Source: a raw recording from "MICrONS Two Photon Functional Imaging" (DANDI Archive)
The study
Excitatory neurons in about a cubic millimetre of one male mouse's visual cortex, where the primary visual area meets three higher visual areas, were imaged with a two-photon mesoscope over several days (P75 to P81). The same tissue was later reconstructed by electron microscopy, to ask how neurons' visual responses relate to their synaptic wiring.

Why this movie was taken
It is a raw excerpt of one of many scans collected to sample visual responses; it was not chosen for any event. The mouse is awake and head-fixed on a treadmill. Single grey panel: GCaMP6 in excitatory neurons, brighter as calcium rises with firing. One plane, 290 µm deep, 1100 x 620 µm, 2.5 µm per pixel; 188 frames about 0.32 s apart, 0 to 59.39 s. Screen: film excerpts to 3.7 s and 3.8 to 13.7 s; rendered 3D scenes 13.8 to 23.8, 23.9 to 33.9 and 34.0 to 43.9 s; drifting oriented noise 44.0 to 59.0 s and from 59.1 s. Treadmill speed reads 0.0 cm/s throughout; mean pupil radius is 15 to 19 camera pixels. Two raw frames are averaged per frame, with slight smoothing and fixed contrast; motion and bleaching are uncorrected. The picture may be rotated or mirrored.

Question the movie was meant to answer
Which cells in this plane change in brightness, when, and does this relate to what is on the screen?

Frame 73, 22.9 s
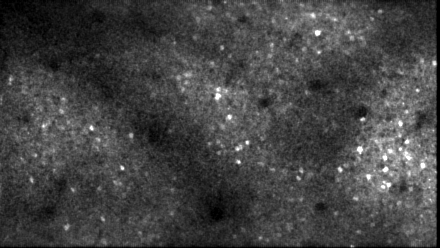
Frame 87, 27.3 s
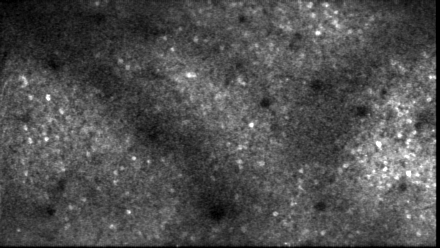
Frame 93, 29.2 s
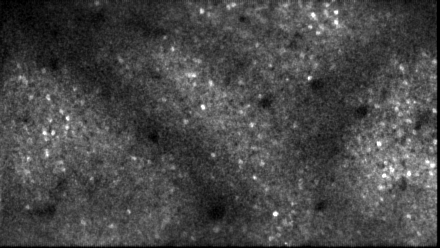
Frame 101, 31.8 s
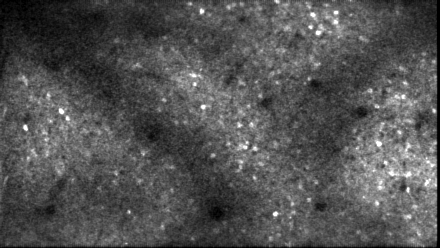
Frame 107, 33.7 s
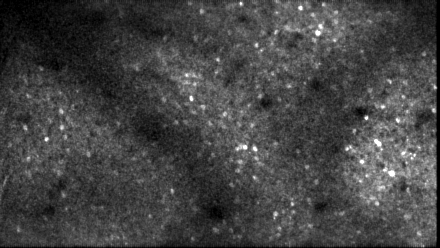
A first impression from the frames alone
Two distant neurons whose long activity roughly matches the second rendered scene. The second rendered scene runs from 23.9 to 33.9 s. The flank neuron is faint at 23.5 s, bright by 24.5 s and bright in every later frame shown to 33.7 s; it is still visible at 35.6 s and no longer prominent by 37.2 s. The lower central neuron is bright at 25.4 s, is less evident near 27 s, and is bright again from 28.6 to 33.7 s. Between them they outlast several rises and falls of neuropil and the turnover of most neighbours. GCaMP6 decay alone cannot sustain roughly 10 s of signal, so repeated spiking is inferred. A stable scene feature in the receptive field is one explanation; persistent recurrent firing is another.

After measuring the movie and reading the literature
Two long bouts near one clip, cause untested
Two visual-cortex neurons 0.31 mm apart stayed active for about ten seconds around one video clip, but one paused partway and the other appears to have started at or just before the clip, and because the clip was seen only once nothing here shows that it caused either bout.

The test that would decide this, repeats of the same clip for these cells, cannot be run here. The available substitute, whether long bouts fit clip starts better than rotated time, gives p=0.12 in this movie and is nominally positive in 1 of 5 usable movies (rec_15988223, p=0.033 uncorrected). Clip-driving is therefore not shown.

What is seen: 2 of 2 named neurons, 311 µm apart, have a long bout around the second rendered scene, and 0 of 2 follow it exactly. The lower central neuron makes a small step at 23.2 s, jumps at 24.1 s, falls to about half, rises again at 27.6 s, stays high to about 34 s and fades by 40 s. The dip holds 1.6-3.5 s without inferred firing, so this is at least two episodes. It also fires in the previous rendered clip and during drifting noise.

The flank neuron needed a correction. A source about 10 µm away brightens from 22 s and again from about 32 to 37 s. With it separated, the neuron is clearly active by the frame stamped 23.50 s, at the switch or up to about 0.7 s before, and leaves half-maximum near 37 s. Timing is good only to about a frame. Its smooth plateau is partly display clipping.

Repeated firing is supported: isolated transients here decay with a median constant of 2.2 s. Motion does not explain the bouts. Frame averaging and smoothing blur edges and mix neighbours but cannot create ten-second bouts; selecting two cells from one excerpt can create an apparent match.

Long bouts are common: 75 in 18% of 421 somata, though neighbour mixing may inflate that and the count depends on gap closing. Six cells fit this clip's window, but 15% of arbitrary windows do as well. Onsets after switches are not raised (p=0.29), and 21 of 75 long bouts straddle a switch widely. In favour of drive, clip-shaped bouts number 14-17 at clip starts against 1-3 shortly before, a contrast the rotation test does not make significant.

I put ordinary visual drive in episodes at 55% and slow intrinsic activity at 35%. A feature fixed for 10 s is unlikely given the moving camera and clip selection. Persistent firing is untested because the stimulus never goes off.

Movie-fields of 0.02-20 s, V1 included, are known (PMC10619982), as are shorter episodes under GCaMP6s (PMC8397750). Nothing new remains beyond two single-trial examples. The full archive, where some clips repeat twice or ten times, could test the cause.

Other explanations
1. Slow intrinsic or state-linked activity overlapping the clip by chance: about 35%. For: the non-significant clip-locking tests, pre-switch rises, and 21 of 75 bouts crossing switches. Against: treadmill zero, 3-s pupil means flat at 15-19 camera px; that coarse record does not exclude it. No spontaneous period is in this excerpt, so untested.
2. Persistent recurrent firing: about 5%. Lower cell stops and restarts; the stimulus never goes off, so untested.
3. One stable feature in the receptive field for 10 s: about 3%. Clips were selected for high optic flow and temporal contrast, and the camera changes course every 1-5 s. Gaze, receptive fields and clip content were not available.
4. Artefact creating the bouts: about 2%. Motion and neuropil do not. A neighbouring source does distort the flank cell's start and end, and display clipping flattens its plateau.

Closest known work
Nearest: PMC10619982 (Purandare & Mehta 2023; passages opened). Spiking movie-fields in head-fixed mice span 0.02-20 s across brain regions, V1 included; tuning persists when immobile; V1 median 157 ms, about 10 fields per cell. Same: multi-second firing during film, several episodes per cell. Differs: repeated trials and spikes there, one showing and calcium here. Left as new: nothing beyond two single-trial examples.
PMC8397750 (Xia 2021; passages opened): GCaMP6s V1 movie responses are repeatable brief episodes, median 0.66 s, right-skewed, several per neuron. Typical episodes are much shorter than these bouts.
PMC8295255 and PMC11373856, passages opened: response persistence reflects stimulus and intrinsic timescales; mouse visual timescales similar for movie and grey screen. Neither describes clip-length bouts.
PMC6458908, passages opened: infraslow rate changes largely set by arousal, in prefrontal cortex. PMC8060029, passages opened: GCaMP6 transients in transgenic mice; I used decay measured here.

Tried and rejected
My own earlier claim that the flank cell ramps from 22.2 s: withdrawn, mostly a neighbour.
Motion, repeated frames: none. Decay alone: rejected. Excerpting and averaging: two-frame averaging and 0.6 px smoothing blur timing by about a frame and mix adjacent cells, but cannot make 10-s bouts; clipping can flatten a plateau; choosing one 59-s excerpt and two cells by eye can create an apparent clip match.
Population pattern at cuts: not unusually different in main (percentiles 0.10-0.80). Long-bout overlap with clips peaks at +1.5 s in main but -3.5 s in rec_15988222: inconsistent.
Non-soma control is weak: only 2 of 400 points passed the contrast threshold and 1 of those 2 had a long bout, so it shows few false detections, not that passing points are short-lived.
Pair correlation 0.85, but 157 pairs are as high or higher, the pair was chosen for similarity and the flank trace is contaminated. Neighbour contamination was not checked for the other 419 somata, so the 18% base rate may be inflated.

